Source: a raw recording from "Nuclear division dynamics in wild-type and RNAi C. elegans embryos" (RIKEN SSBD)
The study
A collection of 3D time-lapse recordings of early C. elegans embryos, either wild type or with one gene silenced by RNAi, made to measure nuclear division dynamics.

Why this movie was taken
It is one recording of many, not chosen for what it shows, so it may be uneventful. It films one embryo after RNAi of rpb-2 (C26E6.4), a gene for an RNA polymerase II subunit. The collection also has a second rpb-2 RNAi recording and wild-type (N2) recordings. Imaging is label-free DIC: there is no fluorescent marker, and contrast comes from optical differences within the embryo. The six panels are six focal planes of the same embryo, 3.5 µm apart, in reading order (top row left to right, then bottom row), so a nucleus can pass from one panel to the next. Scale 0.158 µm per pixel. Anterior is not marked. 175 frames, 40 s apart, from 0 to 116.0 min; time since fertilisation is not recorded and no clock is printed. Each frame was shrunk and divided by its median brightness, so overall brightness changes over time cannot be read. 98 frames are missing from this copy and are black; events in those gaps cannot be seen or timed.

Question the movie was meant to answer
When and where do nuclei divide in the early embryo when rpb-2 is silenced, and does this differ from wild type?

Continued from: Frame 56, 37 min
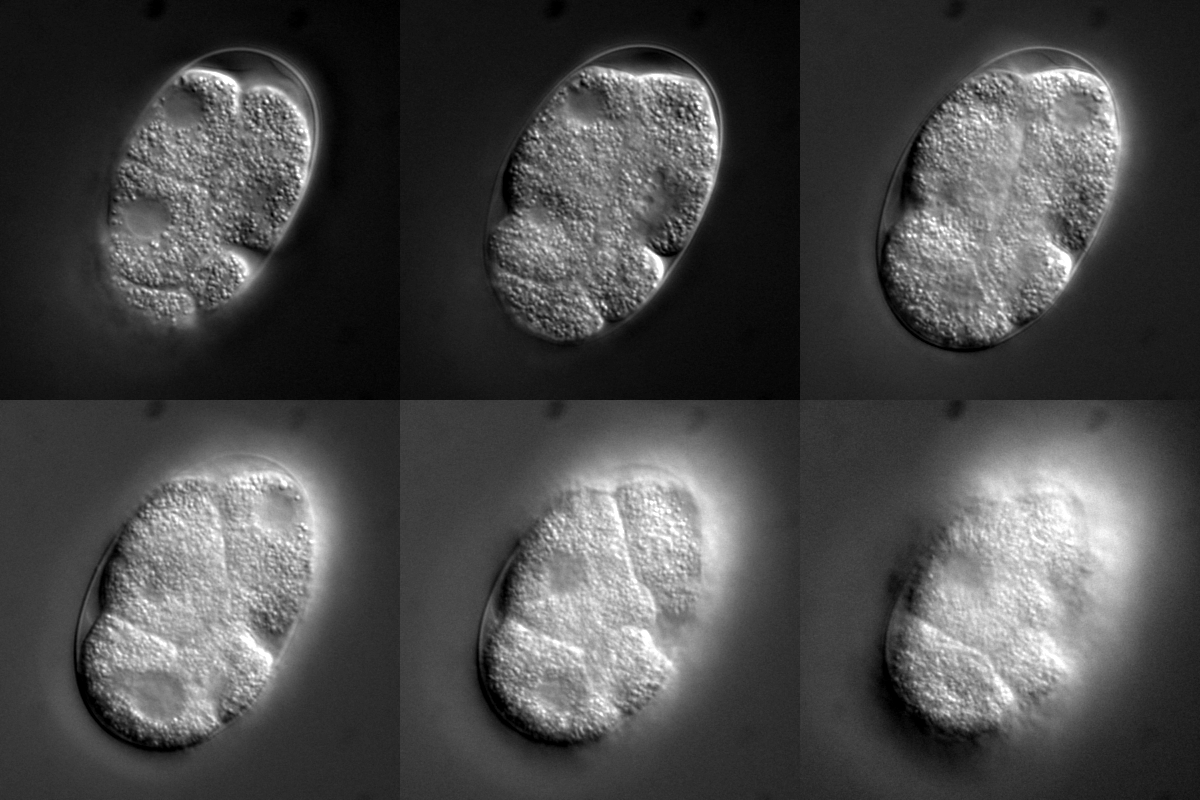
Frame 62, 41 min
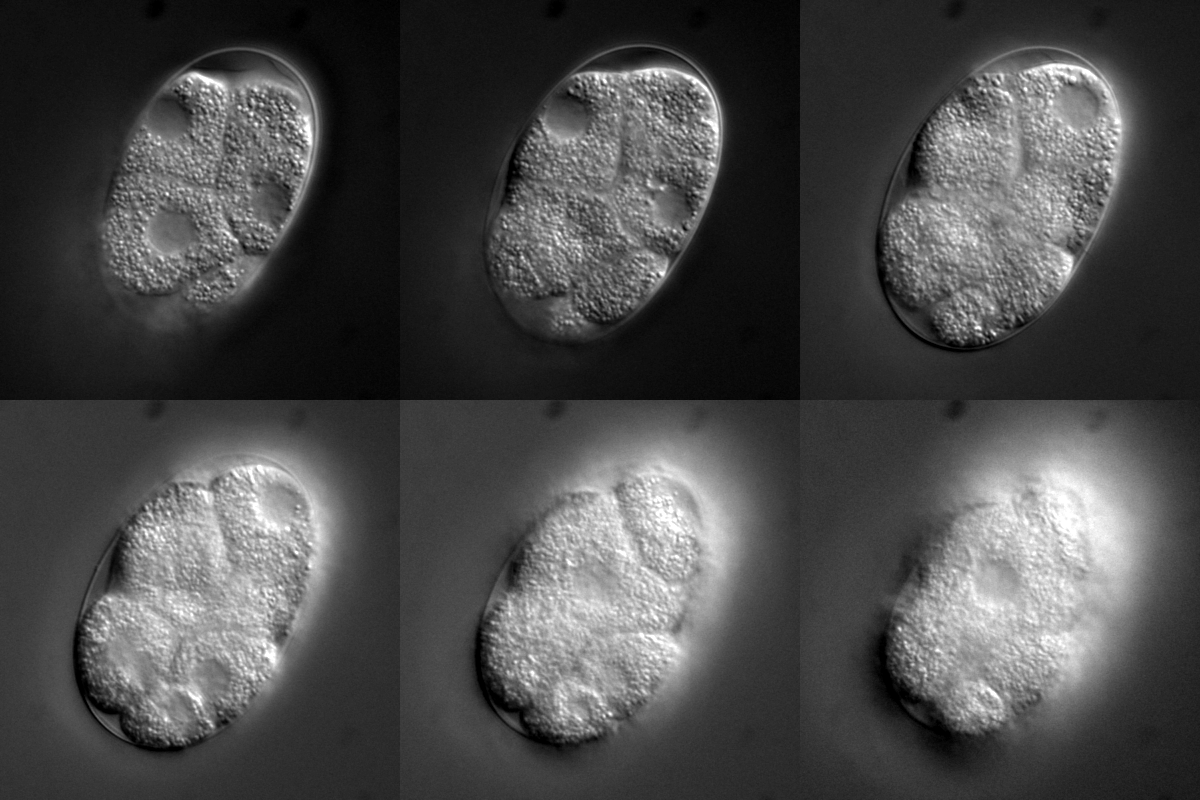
P2 has divided last and unequally, bringing the embryo to a probable eight cells. By 39 min its oval nucleus had given way to a blurred, elongated clear zone, consistent with envelope breakdown and spindle assembly. By 41 min a small, rounded cell sits at the posterior pole beside E, with a larger sister on the flank opposite E. These should be P3 and C. Both contain clear patches that fit re-forming nuclei, but I cannot confirm abscission. In wild type, P2 reverses its polarity so that the smaller germline daughter forms next to E, probably guided by MES-1/SRC-1 signalling. That arrangement is preserved here.

E has lost its rounded bulge and flattened against its neighbours, while E and MS now have clearer nuclei, as expected of cells back in interphase. The AB daughters keep large, round nuclei; the shallow ABp daughter's has moved toward mid-cell, probably through centrosomal microtubules before mitosis. The EMS-before-P2 order is intact, so rpb-2 loss still shows no visible effect.

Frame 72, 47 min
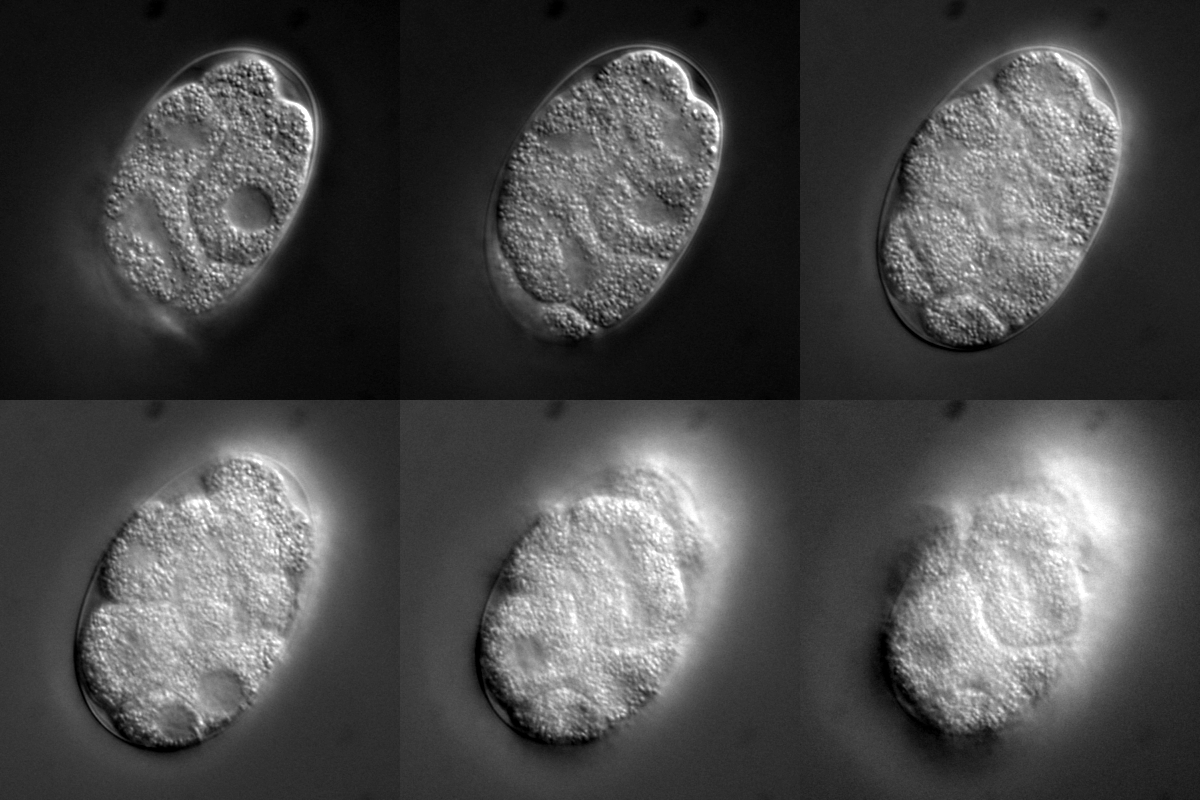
The four AB granddaughters have gone through a nearly synchronous mitosis, taking the embryo to a probable 12 cells: eight AB descendants plus MS, E, C and P3. At 43 min the AB nuclei I could follow were still large and round. By 47 min the shallow ones had given way to irregular or elongated clear patches, with new boundaries between cells and a new notch at the anterior end, consistent with late mitosis or nuclear reassembly. Deep boundaries also changed, but I cannot confirm every cytokinesis or time anaphase across the gap. The AB cycle is about 14 min, like the previous one, so it has not obviously slowed; shared inheritance of cell-cycle regulators probably keeps these sisters in step.

MS keeps a large, sharply round nucleus in the shallowest plane, and E, C and P3 also appear undivided, E with a round nucleus beside P3. AB before MS and E is the wild-type order. E has not divided conspicuously early, but this is a weak test of rpb-2 loss: in other work it is E's daughters, not E, whose lengthened cycle depends on new transcription (PMC4152275).

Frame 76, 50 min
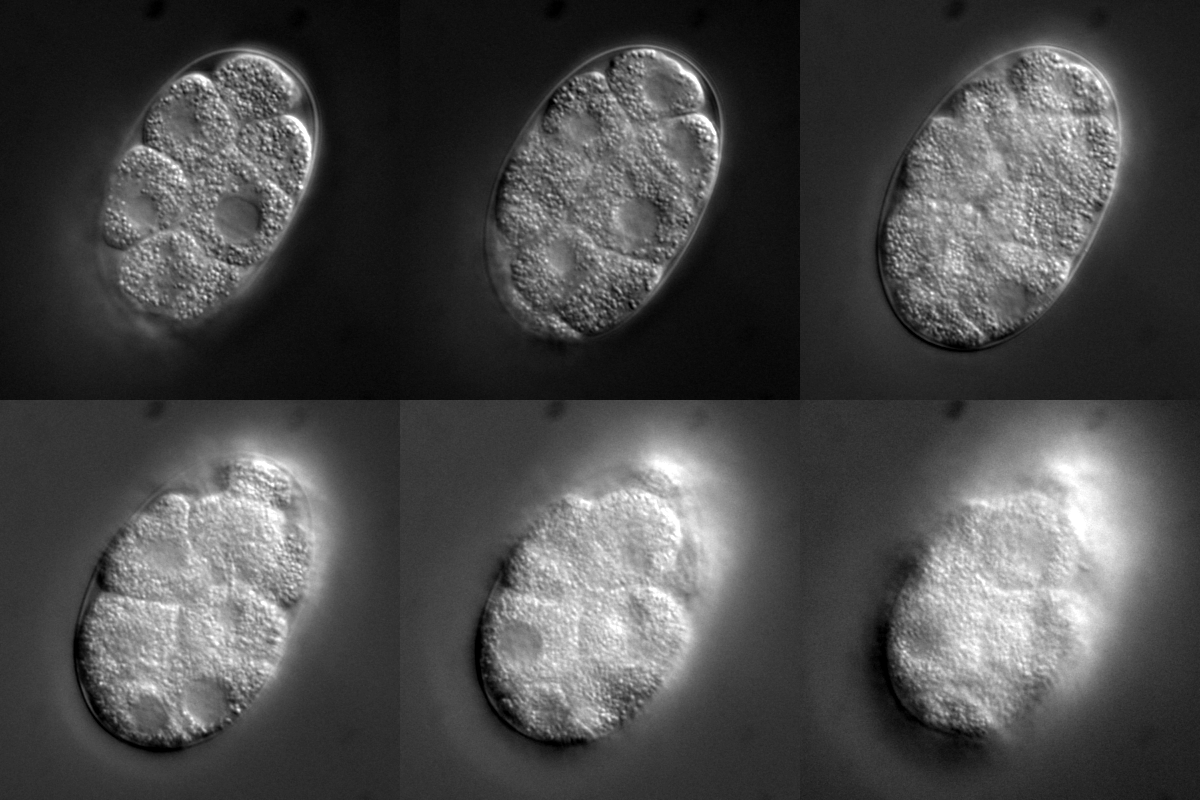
The eight AB descendants have finished dividing and are back in interphase, while MS, E, C and P3 remain undivided, so the embryo stays at about 12 cells. The irregular patches left in the shallow AB daughters have become rounder, granule-free nuclei, and these cells now bulge outward with sharp clefts between them. Residual cortical tension after cytokinesis probably rounds them before adhesion flattens them again. In the deeper planes, new straight boundaries meet near mid-embryo, supporting completed divisions there too, though I cannot confirm every abscission.

MS's large round nucleus has shifted slightly toward the middle of its cell, and C's has become larger and clearer. E and P3 keep neighbouring nuclei in the fourth plane. No envelope in these four cells has visibly broken down, about 13 minutes after EMS divided, so E is not conspicuously early. rpb-2 loss still has no visible effect.

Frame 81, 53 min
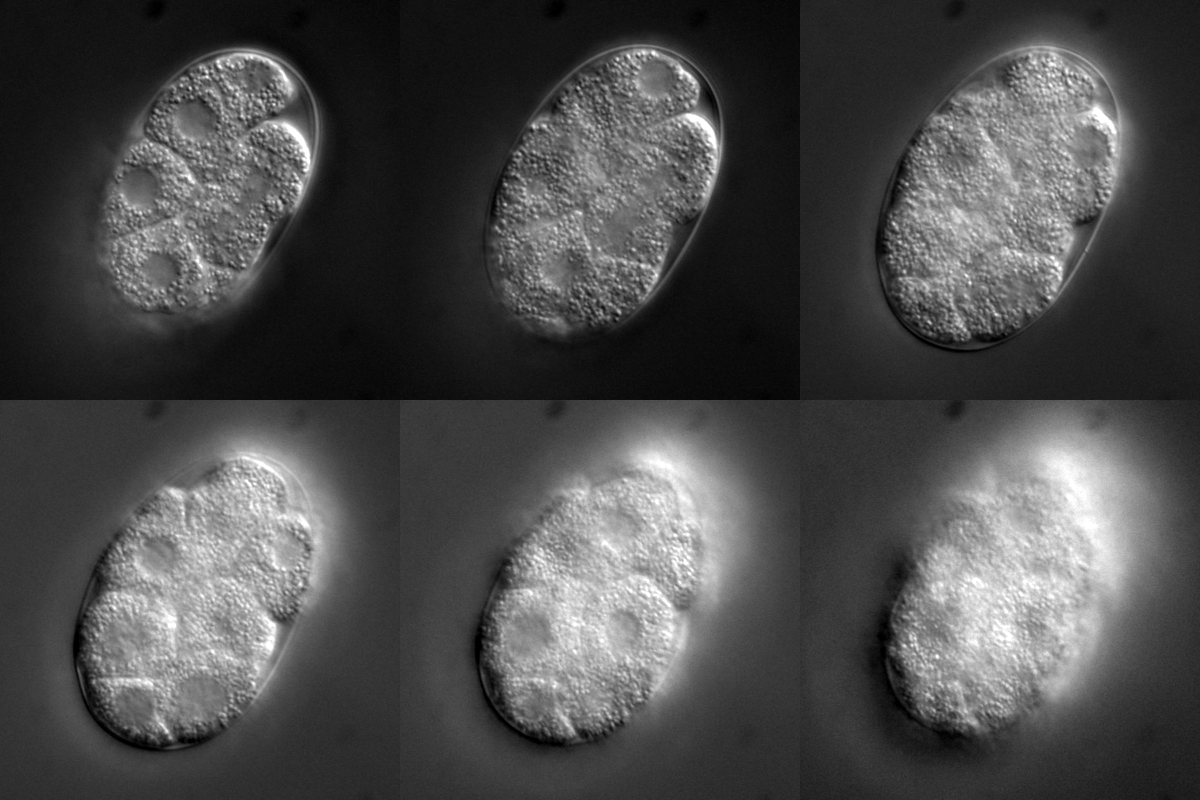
MS has entered mitosis ahead of C and P3, still within a probable 12-cell embryo. Its large, round nucleus has given way to an irregular clear zone in the first two planes, consistent with envelope breakdown and spindle assembly. This happened in the gap, about 13–16 minutes after EMS divided. A space has opened against the shell along the MS–E flank, probably as mitotic rounding raises cortical tension. I see no furrow.

E may be following closely: its compact clear patch has become broader and less defined in the third plane, though a shift in nuclear position could also explain this. C keeps a large, round nucleus and P3 an oval one.

The AB nuclei have become rounder and clearer in both shallow and deep cells, consistent with continued nuclear import during DNA replication.

In wild type, MS divides slightly before E. That order appears preserved, so rpb-2 loss has still not visibly altered timing; E's daughters remain the better test.

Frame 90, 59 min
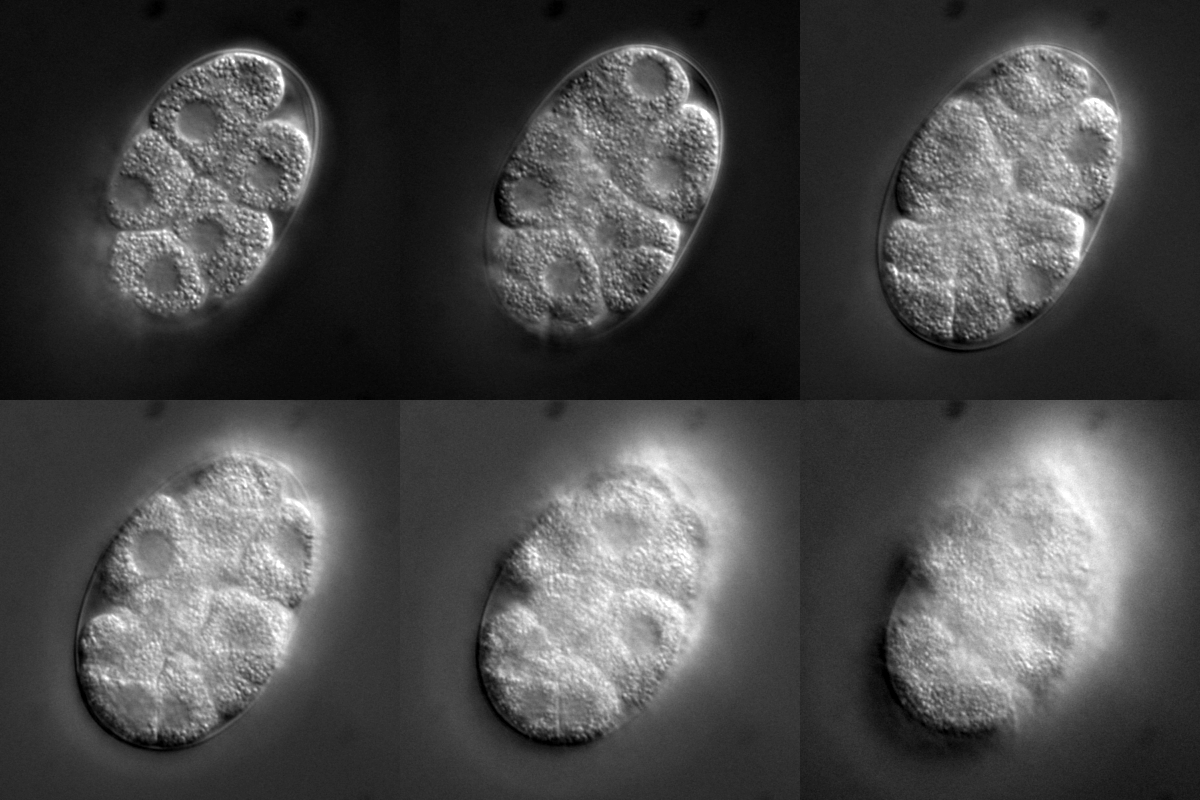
MS and E have both divided by 55 min, and C has entered or passed through mitosis, giving at least 14 cells. At 55 min a cleft already separates two MS daughters in the two shallowest planes, MSa anterior and MSp beside the E cells; their faint clear patches become rounder by 56 min and distinct nuclei by 59 min. E had also furrowed by 55 min, 17–20 minutes after EMS divided. Its daughters are a flank cell, probably Ea, and one beside P3 in deeper planes, probably Ep. By 59 min Ea has a round nucleus, so its envelope has re-formed. Both cleavages fall in the same two-minute gap, but MS lost its nucleus first, so MS leading E slightly remains the likely order.

C's nucleus enlarged through 56 min, then disappeared; new clefts along its flank suggest cytokinesis, but I cannot confirm it. P3 appears undivided, as expected from its wild-type lag. The AB nuclei I can follow remain round and intact.

The useful rpb-2 test now begins: wild-type Ea and Ep take about 40–42 minutes to divide, against 22–24 for MSa and MSp, and ingress before dividing (PMC4152275). The longer cycle needs transcription in the E lineage, notably of the Cdk inhibitor wee-1.1.

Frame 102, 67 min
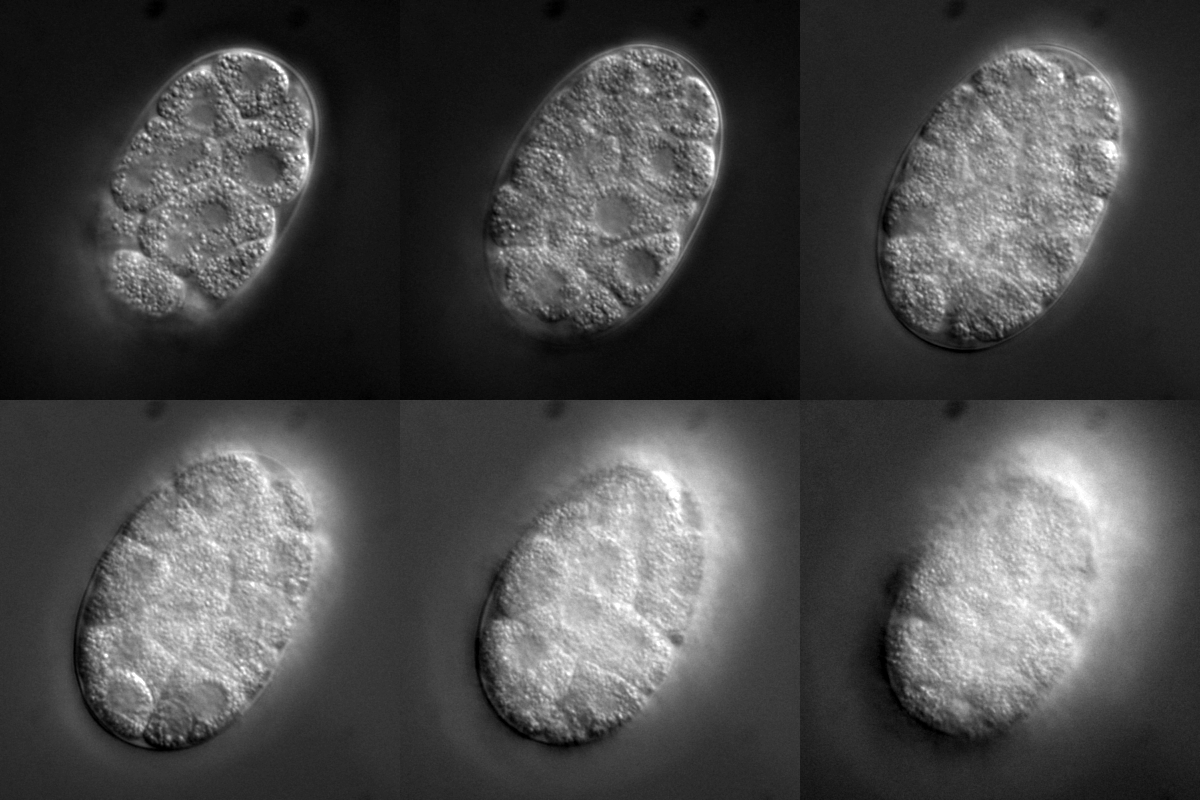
The AB lineage has gone through its next nearly synchronous mitosis, and P3 has probably divided too, taking the embryo to about 24 cells if every AB cell divided. The AB nuclei I can follow were still round at 63 min. By 67 min, smaller cells with new boundaries and small or irregular clear patches occupy the anterior and shallow regions, so mitosis fell mostly in the gap. AB took roughly 18–20 minutes between divisions, against 14 before; wild-type AB cycles also lengthen, so this does not indicate an rpb-2 effect.

Two cells on the former MS flank, MSa and MSp, keep large, round nuclei while their AB neighbours divide, preserving lineage-specific timing. Round nuclei on C's flank by 63 min support completed C division. At the posterior pole, the place P3 held at 63 min is taken at 67 min by a sharply rounded cell with a large nucleus and a much smaller cell, with a small nucleus, wedged between it and Ep. These are probably D and the germline precursor P4, made by another unequal division 23–28 minutes after P2's.

Probable Ea keeps an intact nucleus at the surface and probable Ep one in the fourth plane, about 12 minutes after E divided. That is too early to judge failed ingression, and neither has visibly begun its next division.

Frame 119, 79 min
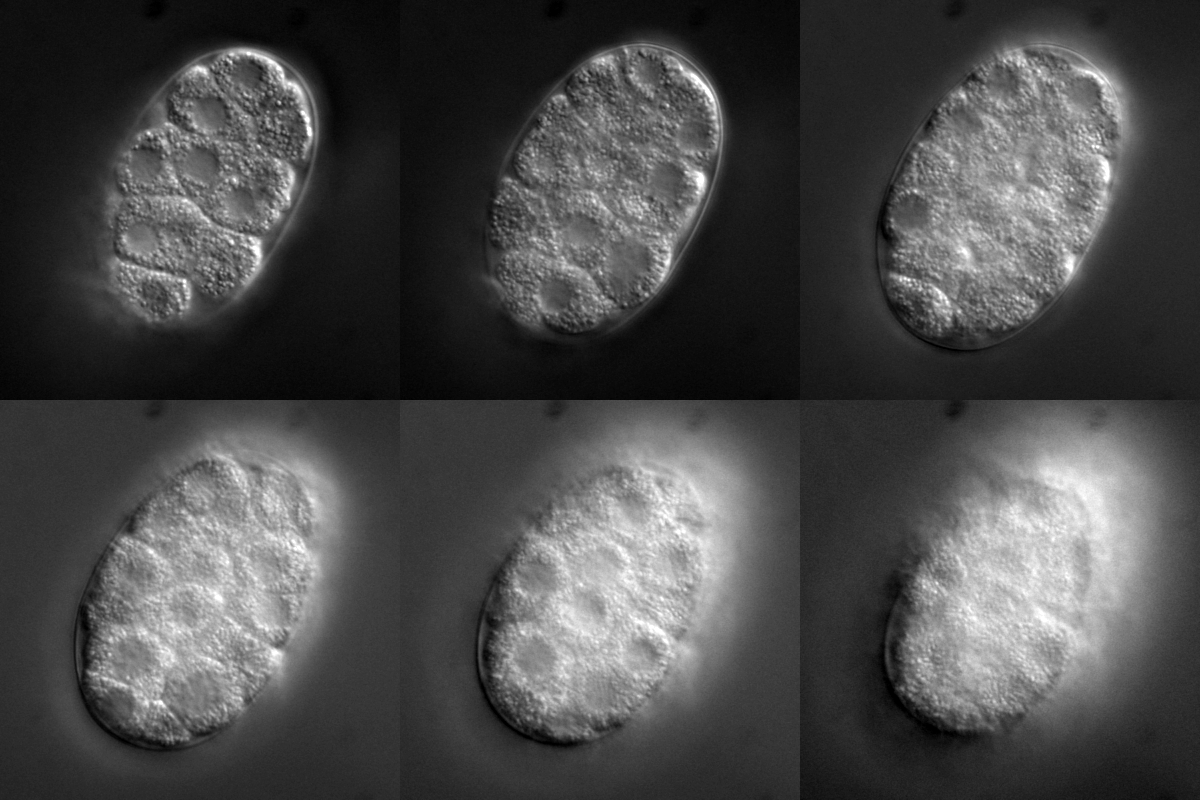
The MS daughters have gone through mitosis, while the AB descendants re-entered interphase. The MS-flank cell's large nucleus, probably MSa's, blurred by 71 min and was gone by 73 min, as its surface drew away from the shell. Its more central neighbour, probably MSp, kept a nucleus through 73 min but lost it by 77 min. Smaller, bulging cells with round nuclei then occupied this region, consistent with two slightly staggered divisions roughly 18–22 minutes after MS divided, though I cannot trace every daughter. That is close to the 22–24 minutes of wild type (PMC4152275). AB nuclei became rounder and larger by 73 min, and those I can follow show no new breakdown.

Probable Ea, in the second plane, and probable Ep, in the fourth, kept intact nuclei throughout. At 79 min both nuclei are large and low in contrast, but Ea still reaches the surface, about 24 minutes after E divided. In wild type, Ea and Ep start ingressing at the 26-cell stage, about now (PMC3583717), through apical actomyosin contraction. Lack of clear inward movement could be an early rpb-2 effect, but slow ingression or mistaken identity is possible. Neither E daughter has divided with the MS cells, so early E-daughter division is not yet supported. The D and P4 candidates show no sign of dividing.

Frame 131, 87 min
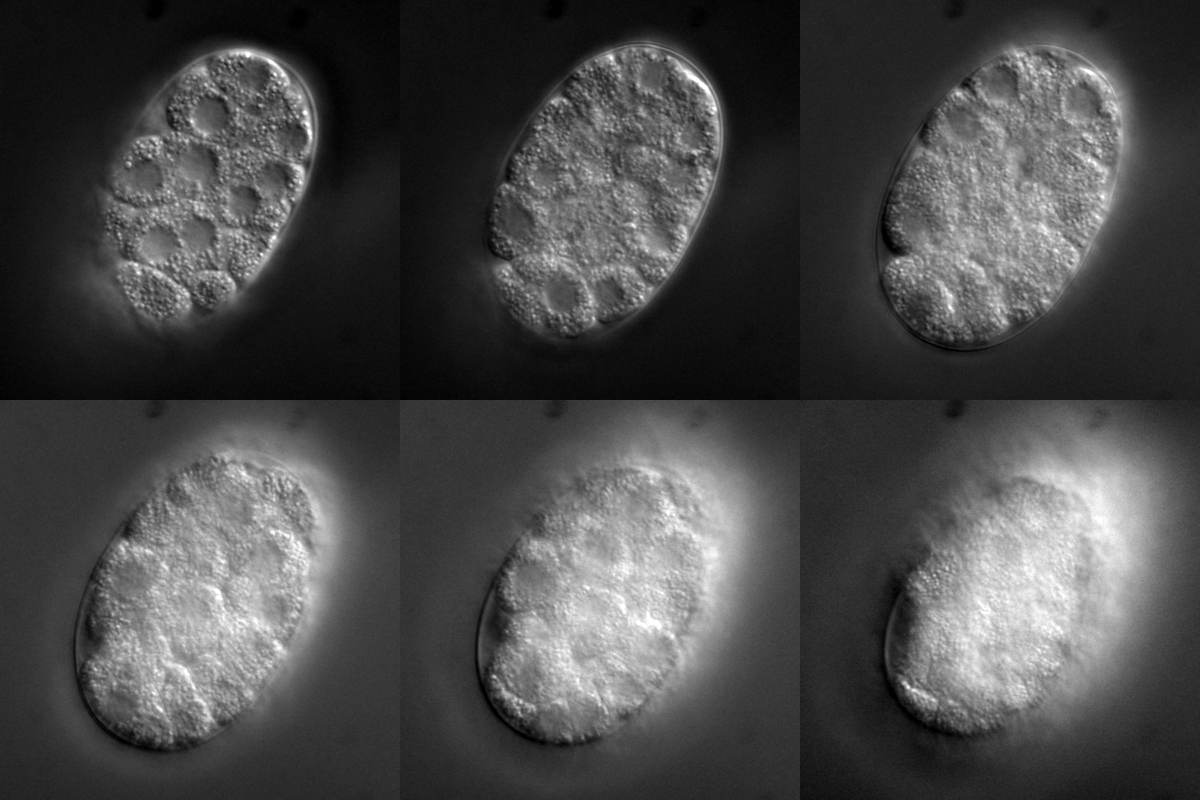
Both E daughters appear to have divided, while the AB descendants I can follow stay in interphase with large, round nuclei. Probable Ea's pale nucleus became indistinct at about 80 min. By 81 min a smaller, rounded posterior cell had separated at that surface site, and by 83 min two nuclei lay side by side there with a boundary between them, as expected of Ea's daughters. Deeper, probable Ep kept a large round nucleus at 80 min and had lost it by 81 min; new boundaries followed by 84 min, though I cannot pair its daughters. A large nucleus toward the C flank persisted until about 84 min but is gone by 87 min, as expected of a C daughter in mitosis.

These divisions came about 25–29 minutes after E divided. Wild-type Ea and Ep wait 40–42 minutes and ingress first, and even mutants lacking wee-1.1 take about 32 (PMC4152275). This is the first probable rpb-2 effect: without enough transcription of gut-fate and cell-cycle genes, E's daughters would keep a short, nearly MS-like cycle. I followed the two cells from E's furrow, but across gaps of up to four minutes, so a mistaken identity is still possible. The MS daughters had already divided, and D was born too recently, so neither explains it easily.

